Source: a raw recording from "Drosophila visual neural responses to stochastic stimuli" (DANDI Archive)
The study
The authors image neurons of the motion-detection circuit in the optic lobe of living fruit flies during visual stimulation. They alter ion channel expression in single cell types to ask how the timing of excitatory and inhibitory inputs bears on the speed tuning of direction-selective T4 and T5 cells.

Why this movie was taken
It is one of many recordings, made to measure visual response dynamics in manipulated and control flies; it was not picked for what it shows and may be uneventful. A female fly expresses the bacterial sodium channel NaChBac in Tm3, an excitatory medulla input to T4. Tm3 neurons carry GCaMP6f (grey, brighter when calcium rises). One two-photon fluorescence panel, 930 nm excitation, scale not recorded. The clip runs 0 to 59.69 s in 195 frames, each averaging 4 raw frames (about 0.31 s, assuming the stated 13 Hz; a series header says 3 Hz, taken to be an error), so faster changes are blurred. It is an excerpt (raw frames 9051-9830 of 11577). The stimulus during it is not stored. Frames appear already motion-corrected, so black margins and jumps can occur; 11 raw frames with large shifts were moved back. Stripes or uniform flicker are probably stray stimulus light. Smoothed 1 px, fixed contrast, no bleaching correction.

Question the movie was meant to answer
Does Tm3 fluorescence change over time in this fly, and if so where, when and how quickly?

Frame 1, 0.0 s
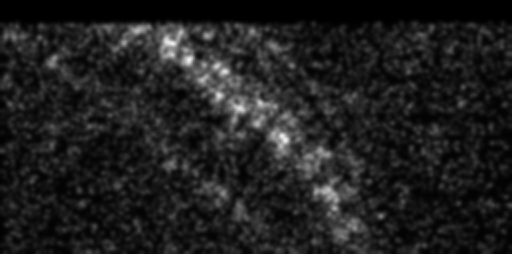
Tm3 neurons relay brightness increments through the medulla to T4. Each cell arborises in the outer medulla, where L1 is a main input, and sends an axon inward through layers M9 and M10 toward the lobula. L1 hyperpolarises to light and releases glutamate, so its inhibition lifts at light onset, with GABA inputs helping to shape the ON response (PMC6845231). Tm3 then depolarises, calcium enters its terminals, and it releases acetylcholine onto T4 dendrites in M10. All this is known from other work.

In this fly, Tm3 also makes NaChBac, a voltage-gated sodium channel that inactivates slowly. In many neurons it produces depolarisations lasting over 100 ms, but in Drosophila Kenyon cells it lowers excitability (PMC12487611), so its effect on Tm3 cannot be assumed. GCaMP6f reports the resulting calcium, though its own kinetics and the 0.3 s averaging would hide a change of that length.

Tm3 processes form one oblique layer of spaced clumps, consistent with arbors repeating column by column. This is probably the M9/M10 terminal layer, and the fainter, broken row running alongside is probably the same cells' arbors at another depth. The layer's top and far ends lie in one stratum, so they should differ in the part of visual space they serve, not in depth.

Fluorescence is modest and uneven along the main layer. The brighter clumps could hold more calcium, more indicator or more membrane in the focal plane, and photon noise adds to the grain. One frame therefore shows where Tm3 arborises, but not whether it is responding.

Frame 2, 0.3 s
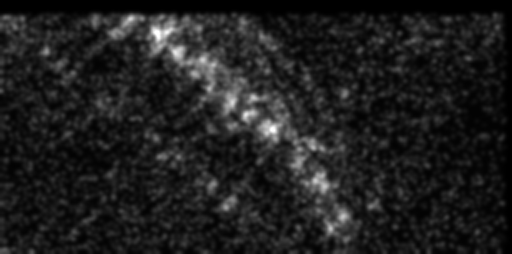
Tm3 terminals show no calcium change here that can be told apart from noise. The whole layer shifts together while the terminal clumps keep their order and spacing, so the brain moved relative to the imaging plane, or the motion correction jumped. In a live fly, such movement probably comes from muscle contractions or pumping of the head tissue.

Once that shift is allowed for, the brightest clump midway along the layer is the same one as before, at similar brightness. A few neighbours look more compact or slightly brighter, including those at the far end of the row, but small focus changes and photon noise could do this. A strong, synchronous Tm3 response would be expected to brighten many columns together, and that is not seen. NaChBac also leaves no visible mark: if it holds some terminals at a raised calcium level, two similar frames cannot separate that from baseline GCaMP6f fluorescence.

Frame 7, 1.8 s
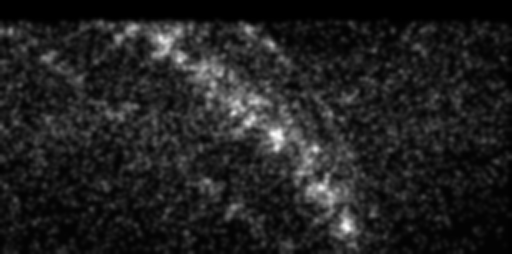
Tm3 terminals in the far half of the layer brighten together, the first sign of a shared calcium rise. By 1.2 s the far-end clump has gained more than half its starting brightness, and its neighbour and the midway clump about a third, each well above the frame-to-frame noise of roughly a tenth. Terminals toward the top end change little. By 1.8 s the midway clump and the neighbour have dropped back part of the way, while the far end holds most of its gain.

Depolarisation of several adjacent columns, with calcium entering within about half a second and then settling to a lower level, could produce this. In other flies, the ON neuron Mi1 gives a transient and then a plateau when light steps up (PMC6845231).

The brain has moved only slightly over these frames, so focus is a weaker explanation than drive, though one rise cannot exclude it. NaChBac could contribute to the peak or to what persists, but nothing here separates it from normal Tm3 behaviour. Without the stimulus timing, the cause of the rise is unknown.

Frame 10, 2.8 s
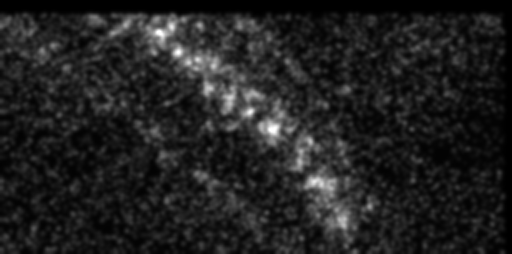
Tm3 terminals at the far end keep part of the calcium signal gained near 1 s. The far-end clump and its neighbour settle at a level below the 1.2 s peak but still above where they began, while the midway clump is back near its starting brightness. Terminals toward the top end stay steady. Sustained drive to the last few columns, after a stronger first response, would fit this, although a small lasting focus change could look similar.

Thin processes beside the main layer come and go between frames. The one curving along its outer side probably consists of Tm3 axons gathering toward the second optic chiasm, which Tm axons cross on their way to the lobula (PMC6797552). These axons hold GCaMP6f too, so their brightening may report calcium as well as a shift of focus, and they are not an independent gauge of focal depth.

The midway clump has been bright throughout, so it probably has dense membrane or high indicator. No signal can yet be credited to NaChBac.

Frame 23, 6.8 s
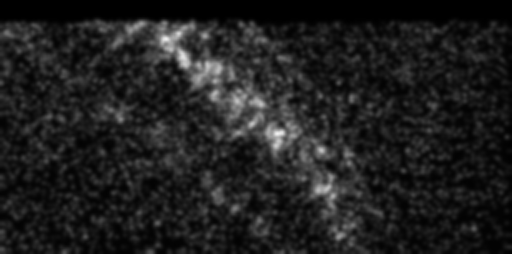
Tm3 terminals at the far end renew their calcium signal and then lose it quickly. From 3.7 s the far-end clump and its neighbour brighten again, joined by a thin process at 4.0 s, and both stay bright to 5.2 s. By 5.8 s both have fallen below their level at the start. The bright phase that began near 0.9 s has therefore lasted about 4.5 s, and the fall takes about 0.6 s.

Continued drive to a few neighbouring columns, ending at about 5.3 s and followed by calcium clearance, would produce this. The decline is close to what GCaMP6f allows: its signal decays over a few tenths of a second or more (PMC5138832). The curving side process also brightens in this phase, as axons of the same columns would. The midway clump changes less and the top end hardly at all.

At 6.2 s the clumps smear into a continuous band, then reappear in order by 6.8 s. This is probably fast brain movement within the averaged frame, and it follows the dimming, so it did not cause it. A NaChBac depolarisation of 100 ms or so would be invisible at this sampling.

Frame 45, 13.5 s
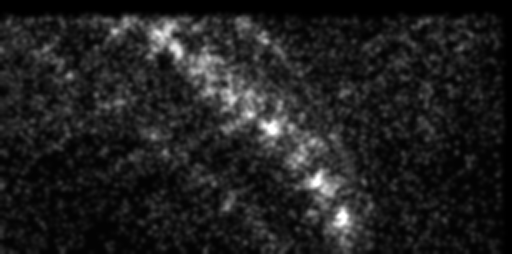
Tm3 terminals at the far end rest and then start a second bright phase. The far-end clump and its neighbour stay dim from 5.8 to 10.2 s. Both brighten at 10.5 to 10.8 s, slip back at 11.4 s, and rise again from 11.7 s. The far end is strong at 12.6 s and, after a brief dip, both are bright and compact at 13.5 s. Terminals toward the top end change much less.

The two rises begin about 10 s apart, with roughly 5 s bright and 5 s dim, which suggests that a stimulus switching on and off drives these columns. The fluctuations within the bright phase may follow the stimulus, since calcium enters and clears within about a second, but noise adds to them. The far end and its neighbour start together, so no sweep between columns is evident.

The curving side process brightens in the same period. Because it probably carries axons of these columns, that fits calcium as well as focus. NaChBac could help sustain the signal, but nothing here isolates it.

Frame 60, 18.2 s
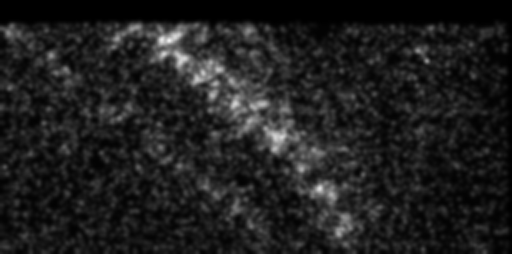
Tm3 terminals at the far end reach a joint peak and then lose their calcium signal together. The far-end clump and its neighbour are both brightest at 14.5 s. Each has lost about half of its gain by roughly 15.5 s, and both approach their resting level between 16.6 and 17.5 s. The midway clump drifts down only slightly, and the top end changes little.

Drive that weakens in both columns at once, followed by calcium clearance, could produce this. The parallel course gives no sign of activity passing from one column to the next. The bright phase has lasted about 6 s since 10.5 s, again followed by dimming.

This decline is slower than the one near 5.5 s and longer than GCaMP6f decay alone would give. Fading drive, slow calcium clearance or a NaChBac-prolonged depolarisation could each stretch it, but one slow fall cannot choose among them. The smear at 17.2 s is probably brain movement and comes when the signal is almost gone.

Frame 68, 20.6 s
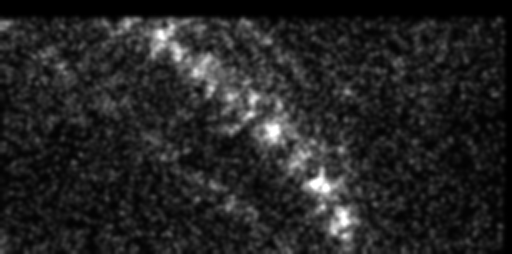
Tm3 terminals across the far half of the layer switch on together within one averaged frame. They are at rest, with only noise-level flicker, until 20.3 s. By 20.6 s the far-end clump has more than doubled, its neighbour has gained about 70%, and the midway clump about 40%. Terminals toward the top end change less.

A shared depolarisation opening calcium channels across several columns could do this within about 0.3 s, which is fast enough for GCaMP6f. The tissue barely shifts between the two frames and a short neurite beside the midway clump looks similar, so focus is a poor explanation.

The bright phases now begin at about 0.6, 10.5 and 20.5 s, close to 10 s apart. Tm3 fluorescence brightens about every 10 s in other recordings of this dataset too, including a control fly and flies with other manipulations. A repeated visual stimulus is therefore the likely cause, although its timing is not stored. The same rhythm in controls also means that NaChBac is not needed to explain it, though it could alter the upstroke.

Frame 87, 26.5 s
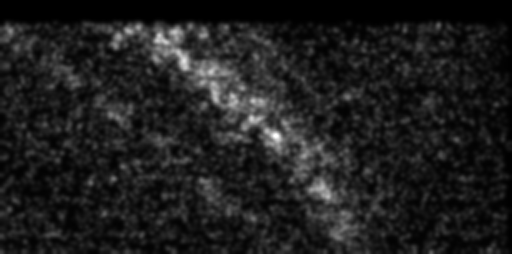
Tm3 terminals at the far end hold a fluctuating bright phase for about 5 s and then switch off together. The far-end clump dips near 21.2 s, recovers, peaks at 23.4 s, dips again near 24.2 s and is brightest at 25.2 s. Its neighbour stays bright throughout and also peaks at 25.2 s, and the midway clump stays moderately raised.

Continued drive whose strength varies would give such peaks, and the neighbour would look steadier if its input fluctuates less. The later peaks belong to the same phase as the 20.6 s rise, so they do not disturb the 10 s spacing.

Between 25.2 and 26.2 s the far end, its neighbour and the midway clump all fall, the far end almost to rest. The layer stays in register and mostly sharp at 26.2 and 26.5 s, while terminals toward the top end are unchanged, so calcium clearance after drive ends explains the loss better than defocus. The phase has lasted about as long as the first. NaChBac could support part of it, but a stimulus of that length would suffice.

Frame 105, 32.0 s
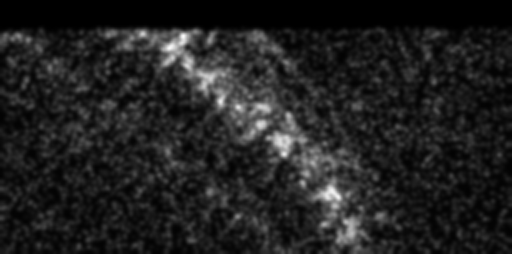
Tm3 terminals at the far end stay at rest for about 4 s and then start a fourth bright phase. Both end clumps lie near their lowest level from 26.5 to 29.8 s while the layer remains in register, which supports calcium clearance as the reason they dimmed. The neighbour begins to rise at 30.2 s and peaks at 30.8 s. The far end is brighter at 30.5 to 31.1 s. Both drop at 31.4 s and then recover by 32.0 s.

This onset comes about 10 s after the last, as expected if the same stimulus has returned. The two columns rise within about 0.3 s of each other, so they again appear to share one source of drive. The dip at 31.4 s may be a brief gap in that drive, or partly noise.

The curving side process also brightens, as the axons of these columns would. The return to rest between phases argues against NaChBac holding these terminals in a continuous plateau.

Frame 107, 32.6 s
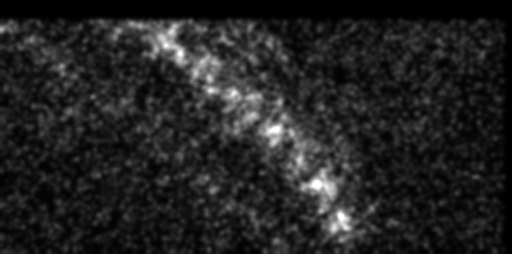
Tm3 terminals at the far end brighten further across a brief brain movement. At 32.3 s the whole layer smears into a band, as at 6.2 and 17.2 s, probably because fast tissue movement was averaged within the frame. By 32.6 s the layer has moved to a new position and the clumps are sharp again, with the far end about a third brighter than at 32.0 s and its neighbour about a fifth brighter. The midway clump is little different, and the top end changes little.

The movement falls inside a bright phase that began at about 30.5 s, so stronger drive and more calcium entry could explain the rise. However, the focal plane may have changed with the layer's position, and one frame after the jump cannot separate the two. A fine process beside the far-end clump appears at the same time, which fits either reading.

NaChBac could prolong this signal, but its decay is not yet visible.

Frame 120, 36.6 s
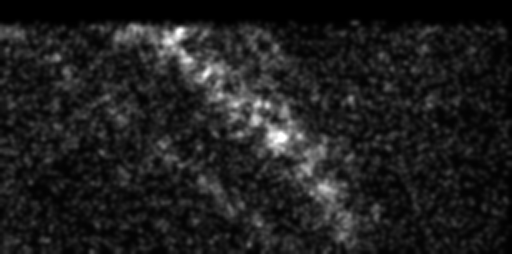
The Tm3 terminal midway along the layer gives the strongest signal of its own so far, while the far-end phase comes to its close. The midway clump is subdued at 33.8 s, jumps by 34.5 s, peaks at about 35.1 to 35.4 s some 60 to 70% above rest, and is partly faded at 36.6 s. The far-end clump peaks at 32.9 s, stays moderately raised until 35.4 s and drops at 35.7 s. Its neighbour is bright to 35.4 s and falls by 35.7 s.

The end columns thus stop together about 5 s after they began, as in earlier phases, probably because the repeated drive ended. The midway column joins late, rises within about 0.6 s and outlasts them. Separate input to that column, or a depolarisation that persists there, would explain this better than one shared signal. Focus fits less well, because the layer hardly moves when the clump brightens and neighbouring terminals do not change with it.

The midway clump's brightness therefore includes changing calcium, beyond dense membrane. NaChBac could sustain such a signal, but this response cannot show that.

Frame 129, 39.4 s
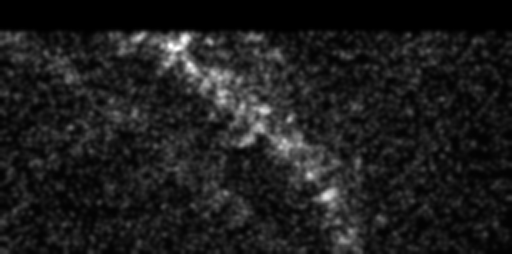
The Tm3 terminal midway along the layer gradually loses its calcium signal, while the end terminals are already at rest. The midway clump is still clearly raised at 36.9 to 37.8 s, duller at 38.2 s and near its resting level by 38.5 to 38.8 s. It fell over about 3 s from its peak, and was raised for about 4 s in all. The far-end clump and its neighbour stay low throughout, with only noise-level changes in shape and brightness.

GCaMP6f usually decays faster than this, so residual drive or slow calcium clearance is probable. The far-end columns fell within a frame or two at 35.7 s, so the slow decline is peculiar to the midway column. NaChBac could prolong the depolarisation there, but controls would be needed to show it.

The tissue keeps drifting, and the layer is displaced most at 39.1 to 39.4 s, so some of the last dimming may be defocus. Nothing suggests a new response shared across columns.

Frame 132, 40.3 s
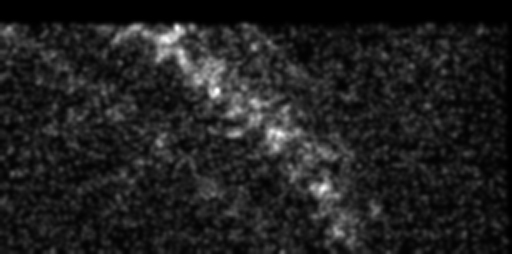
Tm3 terminals show no clear calcium change, because brain movement dominates this second. The layer is displaced farther at 39.7 s than at any earlier time, smears at 40.0 s while it swings back, and is sharp near its usual position by 40.3 s. Muscle activity in the live fly probably causes such jumps.

The midway clump looks more compact at 39.7 and 40.3 s than at 39.4 s, but its brightness stays within noise of its resting level. This is probably a change of focus and not renewed calcium entry. The short neurite beside it shrinks, nearly disappears and returns as a detached segment, which fits movement through the focal plane.

The far-end clump and its neighbour are also near rest. A small spot in the upper half stands out only at 40.3 s, too briefly to call a response or a NaChBac effect.

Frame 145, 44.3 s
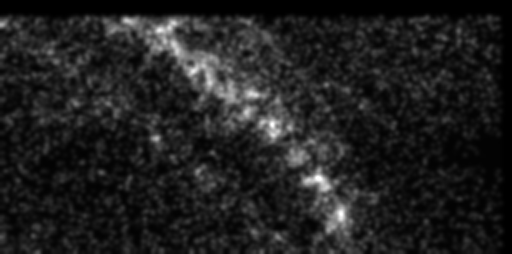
Tm3 terminals at the far end enter a fifth bright phase, with two peaks inside it. The neighbour rises slightly from 40.6 s, and the far-end clump follows more clearly by 41.8 s. The far end peaks at 42.5 s, falls to near rest at 43.4 s and is bright again at 44.3 s. Its neighbour stays raised throughout with smaller swings. The midway clump varies little, and the top end shows no matching rise.

The start, at about 41 s, is again close to 10 s after the previous one, so the same repeated drive is the likely cause. The far-end column seems to follow changes in that drive more sharply than its neighbour, with calcium partly cleared between the peaks, although photon noise contributes.

The short neurite beside the midway clump is visible at 42.5 s but not at 44.3 s, so the two peaks do not share one focal state there. The first peak fades within about 0.9 s, close to what GCaMP6f decay allows. NaChBac events of a tenth of a second or so would be hidden by the averaging.

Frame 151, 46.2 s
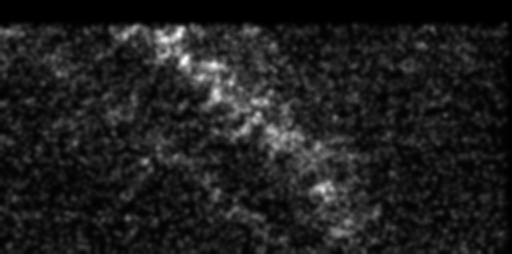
Tm3 terminals in the far half of the layer lose their calcium signal almost together as the fifth bright phase ends. The far-end clump holds a moderate level until 45.2 s, drops by 45.5 s and is near rest at 46.2 s. Its neighbour is still bright at 45.2 s, lower at 45.5 s and at rest by 45.8 to 46.2 s. The midway clump, slightly raised at 44.9 s, falls in the same half second.

Drive to these columns ending at one time, followed by calcium clearance, explains the shared fall. It comes after about 5 s of raised signal, as in the earlier phases. Terminals toward the top end keep their brightness, so bleaching or a general loss of light is unlikely.

The layer drifts a little and the fainter parallel row becomes clearer at 46.2 s, so a small focus change may add to the last step, but the main fall comes first. The fall takes under a second, so nothing here requires a long NaChBac-driven plateau.

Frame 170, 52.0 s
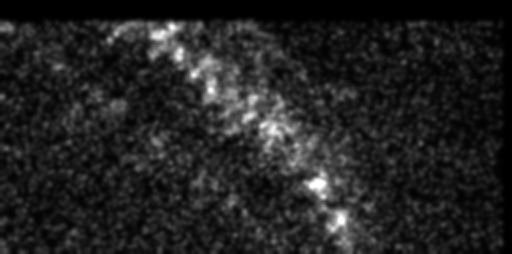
Tm3 terminals at the far end rest for about 4 s and then start a sixth bright phase. From 46.2 to 49.8 s both end clumps stay near their lowest level. The neighbour looks brighter at 47.1 s, but only for about a frame, too briefly to call a response. At 47.7 to 48.0 and 49.2 to 49.5 s the layer blurs, probably through brain movement, yet the sharp frames between show the same low signal.

The neighbour rises gradually from about 50.8 s and the far end flickers upward, then both are clearly brighter at 52.0 s, while the midway clump and top end change less. The phase begins about 10 s after the previous one, which again points to a repeated stimulus driving these columns.

The start is slower than at 20.6 s, so the response may be weaker or the focus slightly different: the layer shifts a little by 52.0 s. The rise could be boosted by NaChBac, but nothing here tests that.

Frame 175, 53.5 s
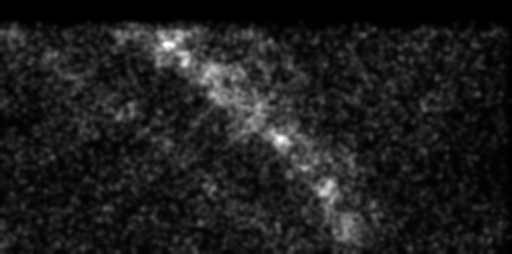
Tm3 terminals at the far end lose the calcium signal seen at 52.0 s, probably because drive to these columns weakens and calcium is cleared. The far-end clump declines steadily from 52.0 s and has lost more than half of its gain by 53.2 s. Its neighbour holds until 52.6 s and then falls in steps. At 53.2 s the arbors near the top end look much as they did at 52.0 s, yet both end clumps are weaker, which favours calcium clearance over defocus.

Brain movement then blurs the upper half of the layer at 53.5 s, so the last dimming is less certain. The midway clump varies only within noise, and its apparent fragmentation, with the changing neurite beside it, is probably focus.

This phase has been raised for only about 3 s, since roughly 51 s, and is strongest for about 1 s, shorter than the earlier phases of about 5 s. Tm3 may be adapting to repeated drive, the drive may have differed, or focus may have drifted. None of this indicates a long NaChBac-driven plateau.

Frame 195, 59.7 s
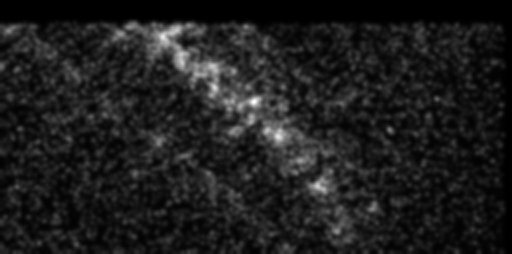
Tm3 terminals at the far end finish the clip at rest. The far-end clump and its neighbour are near their lowest level by 54.2 s. The neighbour lifts a little between 54.5 and 55.7 s, and the far end faintly at 55.1 to 56.0 s, then both stay low to the end. The neighbour remains visible as a compact clump to 57.5 s, but at its resting brightness.

At 58.8 s the midway clump and the neighbour look dull and diffuse together, and the short neurite beside the midway clump fades too. The layer is displaced then and smeared at 59.1 s, so movement and defocus are likelier than a fall in calcium. The clip ends before another rise would be due on the 10 s rhythm.

Over the minute, six bright phases began about 10 s apart. The far end rose most, by about 90% on average over rest, its neighbour by about 50%, the midway clump by about 14% and the top end by less than 10%. A repeated stimulus is the likely cause, but without its timing or matched controls no part can be credited to NaChBac.

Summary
Tm3 neurons carry brightness-increment signals from the outer medulla to T4; this is known from other work. Light depolarises Tm3, calcium enters its terminals, and acetylcholine is released onto T4 dendrites. NaChBac can prolong depolarisation by over 100 ms, but it can also lower excitability, as in Kenyon cells (PMC12487611).

Here, Tm3 arbors form a row of column-like clumps, probably the M9/M10 terminals. Terminals at the far end of the row went through six bright phases, beginning at about 0.6, 10.5, 20.5, 30.5, 41 and 51 s. The first five lasted about 5 to 6 s and the last about 3 s, each followed by a return to rest. The far end and its neighbour rose and fell almost together. The midway clump followed weakly, apart from a strong signal of its own from 34.5 to about 38 s. Terminals toward the top end changed little.

Brain movement smeared or shifted the layer repeatedly, as at 6.2, 17.2, 32.3, 40.0, 47.7 to 48.0 and 49.2 s, but it does not account for the phases. At the end, the far-end terminal is at rest.

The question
Yes, Tm3 fluorescence changes, in a rhythm of about 10 s with roughly 5 s bright and 5 s dim. Background-subtracted fluorescence in the bright phases exceeded rest by about 90% in the far-end clump, 50% in its neighbour, 14% midway and under 10% toward the top end. The gain at the far end stays almost the same when bright and dim frames with matching brain position are compared, so movement within the plane does not explain it; a focus change linked to the rhythm cannot be fully excluded.

The fastest rise took about one averaged frame (20.3 to 20.6 s); others took up to 1 s or so. Falls took from under 1 s to about 3 s. Faster kinetics are hidden by averaging and GCaMP6f. Four other flies of this dataset, one of them a control, show a rhythm of about 10 s too, so a repeated visual stimulus is the likely cause, although its timing is not stored. These comparisons do not isolate NaChBac.

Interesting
1. *The response is graded along one layer.* It falls from about 90% at the far end to under 10% at the top end. In the other flies most of the layer responded. The stimulus may have covered only part of these columns' visual field, or the top-end terminals may respond poorly. Confidence in the gradient is high and in its cause low. Mapping receptive fields with local flashes would test it.

2. *The midway column fires once on its own.* It rose by 60 to 70% at 34.5 s, late in the fourth phase, and outlasted the end columns by about 2 s. Separate local input, or a depolarisation prolonged by NaChBac, could do this. Confidence that it is calcium is moderate, because it happened once. Repeated identical flashes in flies with and without NaChBac, with voltage imaging, would separate these.

3. *The brain's position follows the same rhythm weakly.* On average the layer sits slightly apart in bright and dim phases, by less than a tenth of the spacing between clumps. The fly may react to the stimulus by moving, which could also alter focus or Tm3 gain. Confidence is low. Filming the fly's behaviour while imaging in volume with a calcium-insensitive red marker would test it.

